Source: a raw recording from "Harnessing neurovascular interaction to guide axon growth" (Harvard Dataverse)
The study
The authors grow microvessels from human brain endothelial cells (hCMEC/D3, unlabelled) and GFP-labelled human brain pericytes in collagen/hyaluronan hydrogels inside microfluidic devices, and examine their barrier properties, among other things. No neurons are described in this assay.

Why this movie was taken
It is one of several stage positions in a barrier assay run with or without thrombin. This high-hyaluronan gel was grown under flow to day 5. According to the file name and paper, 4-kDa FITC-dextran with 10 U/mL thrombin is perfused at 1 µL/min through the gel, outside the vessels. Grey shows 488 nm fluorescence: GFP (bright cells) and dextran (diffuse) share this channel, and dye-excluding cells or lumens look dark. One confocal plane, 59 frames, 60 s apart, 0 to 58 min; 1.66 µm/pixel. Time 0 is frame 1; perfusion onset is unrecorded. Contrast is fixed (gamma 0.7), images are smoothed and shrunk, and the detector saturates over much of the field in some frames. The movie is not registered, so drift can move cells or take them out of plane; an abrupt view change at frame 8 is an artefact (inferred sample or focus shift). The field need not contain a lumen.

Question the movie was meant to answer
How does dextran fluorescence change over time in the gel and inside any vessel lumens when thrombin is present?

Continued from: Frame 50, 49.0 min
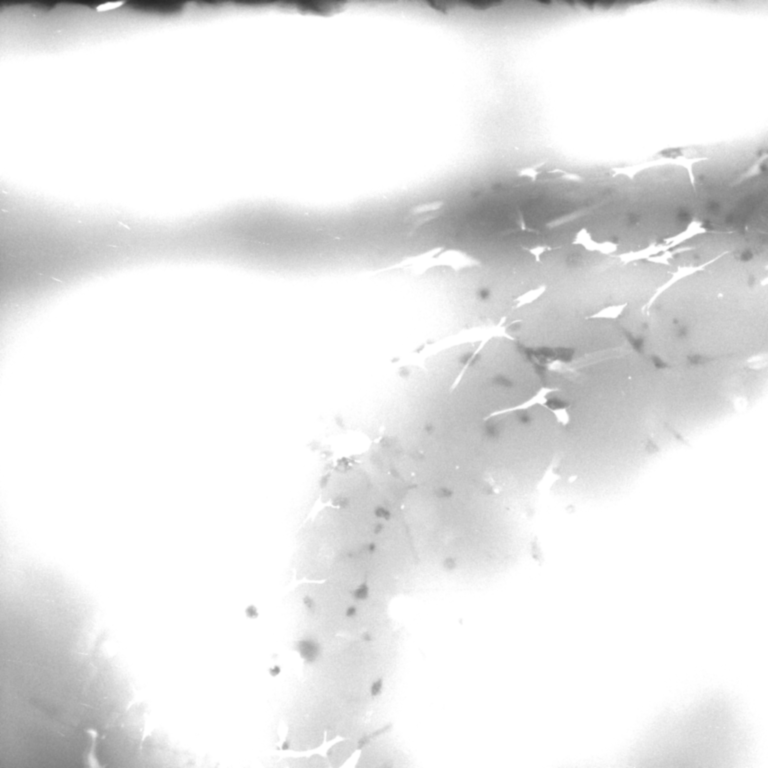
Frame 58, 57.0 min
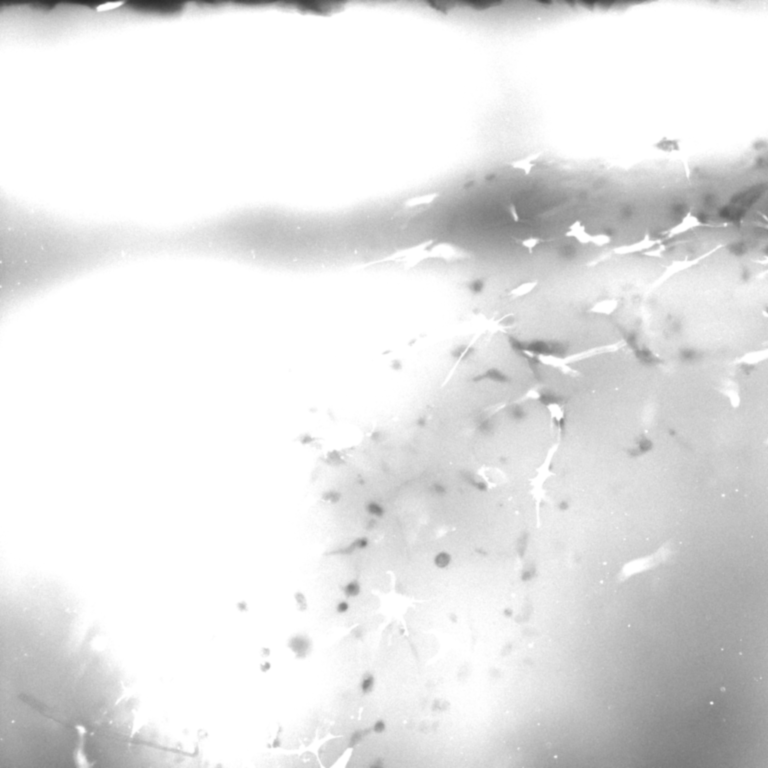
The second dextran pulse moves inward and then partly clears from the far side. At 50 min the tracer floods almost the whole central gel, while a dimmer zone widens from the far lower-right corner. By 52 min that side is mid-grey and the centre has largely come out of saturation; the gel then keeps dimming more slowly, and the lower-centre gel leaves saturation only by about 55 to 57 min. The 7 to 8 min burst behaved similarly, so pressure-driven flow is again likely, with dye-poorer fluid probably following the pulse. Bright specks that change place each minute on the far side also suggest moving fluid.

As saturation lifts, GFP-negative bodies reappear dark, including a beaded row and a round cell, so they still exclude tracer after a second exposure. The star-shaped and branched pericytes emerge with their arms extended, sharpening over minutes as gel cells drift together, by 10 to 15 µm, away from the far side; refocusing fits better than growth.

The lower-left strand also returns, so its earlier fading was probably defocus and glare. With no resolved lumen, thrombin's junctional effect remains untested.

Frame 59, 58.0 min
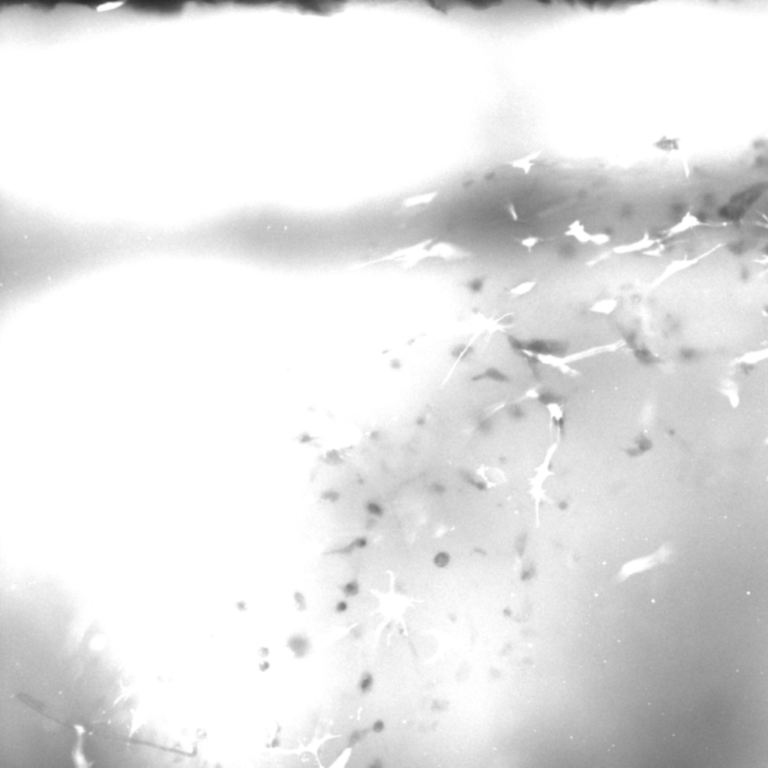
The dextran distribution barely changes in this last minute: the saturated boundaries hold and the far side stays mid-grey, so the second pulse has settled without another surge. Specks on the far side still change place between frames, so fluid there is probably still moving. Gel pericytes and dark bodies shift together by a few micrometres at most, away from the far side, while the far channel-edge cell stays put. The matrix is therefore still creeping, with no sign of pericytes contracting.

The branched cluster, the round cell and the broad dark body at the upper gel border all still exclude tracer after about 50 minutes in dye-filled gel. That broad body could be a cord or vessel, but no wall encloses a measurable lumen.

For this position, the movie answers the gel half of the question: dextran rose in flow-driven bursts separated by slower spreading. It shows neither leakage into vessels nor an intact barrier, so thrombin's junctional effect stays unresolved, especially without a thrombin-free comparison.

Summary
This gel models the brain microvessel wall: unlabelled endothelial cells and GFP-labelled pericytes share a collagen/hyaluronan matrix, and dextran tests the barrier from outside. At 0 min the matrix was almost dye-free around spread, branched pericytes. A weak, uneven haze entered the cell-free channel side by 6 min. At 7 to 8 min dextran flooded the field, too fast for diffusion alone; cells moved only about 2 µm per minute then, and overlapping positions flooded in the same minute, so this was dye arriving through the device rather than a sample jump. GFP-negative bodies, probably endothelial, appeared dark by excluding dye.

From 11 to 48 min the gel loaded more slowly, probably by diffusion with interstitial flow, while the far lower-right side, probably open fluid beyond the gel edge, dimmed from 13 to about 20 min and then refilled. A small pulse crossed the gel at 32 min. A second surge began at 49 min, flooded the centre at 50 min and cleared partly by 52 min, then more slowly. The gel meanwhile moved roughly 40 to 60 µm, mainly away from the channel, by 22 min, then drifted back toward the channel and the saturated side, taking cells out of the plane and back. Pericytes that stayed sharp showed no clear contraction, and many dark bodies still excluded dye at 58 min.

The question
Partly. Dextran in the gel rose from near zero (0 min) to widespread signal (8 min), spread slowly and unevenly (11 to 48 min, with a loss on the far side and a brief pulse at 32 min), and surged again at 49 to 50 min, ending brighter than at 8 min over much of the gel. Saturation and drift limit this to a qualitative time course, and the bursts follow perfusion, so they report no barrier change.

For lumens, the movie gives no answer. The broad dark body at the upper gel border, present at 8 and 58 min, is the best vessel candidate, but it could be a solid cord. Dye exclusion by cells reports intact membranes, not tight junctions; similar dark bodies persist in a static, thrombin-free high-hyaluronan gel from the same study. Without a resolved lumen or a matched flow-grown, thrombin-free comparison, thrombin's effect cannot be judged.

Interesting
1. Pericytes repeatedly touch dye-excluding bodies. The forked pericyte beside the dark cluster at 8 min apparently returns in the same arrangement at 58 min. This could be mural-cell recruitment to endothelial cords or clusters. I am moderately sure of the contacts but unsure of the identity. CD31 and basement-membrane staining in confocal stacks, compared with randomised cell positions, would test it.

2. The gel probably behaves as a poroelastic matrix: cells shift together while a channel-edge cell stays put, fastest in the first 15 minutes after dye arrives, and parts of the 8-min view return by 58 min. Pressure might therefore strain the cells mechanically. The fixed cell argues against stage drift, and I am sure of the collective movement. I am less sure of its cause: in other endothelia thrombin acts through RhoA and myosin (PMC8987612), so some cell-driven compaction is not excluded. Embedded beads, pressure logging and z-stacks, with and without thrombin, would separate these.

3. Many endothelial-like cells remain rounded or in short strands at day 5, suggesting incomplete tube formation here, perhaps through matrix or flow conditions. Confidence is low from one plane. Endothelial labelling, viability staining and comparison across hyaluronan and flow conditions would test it.

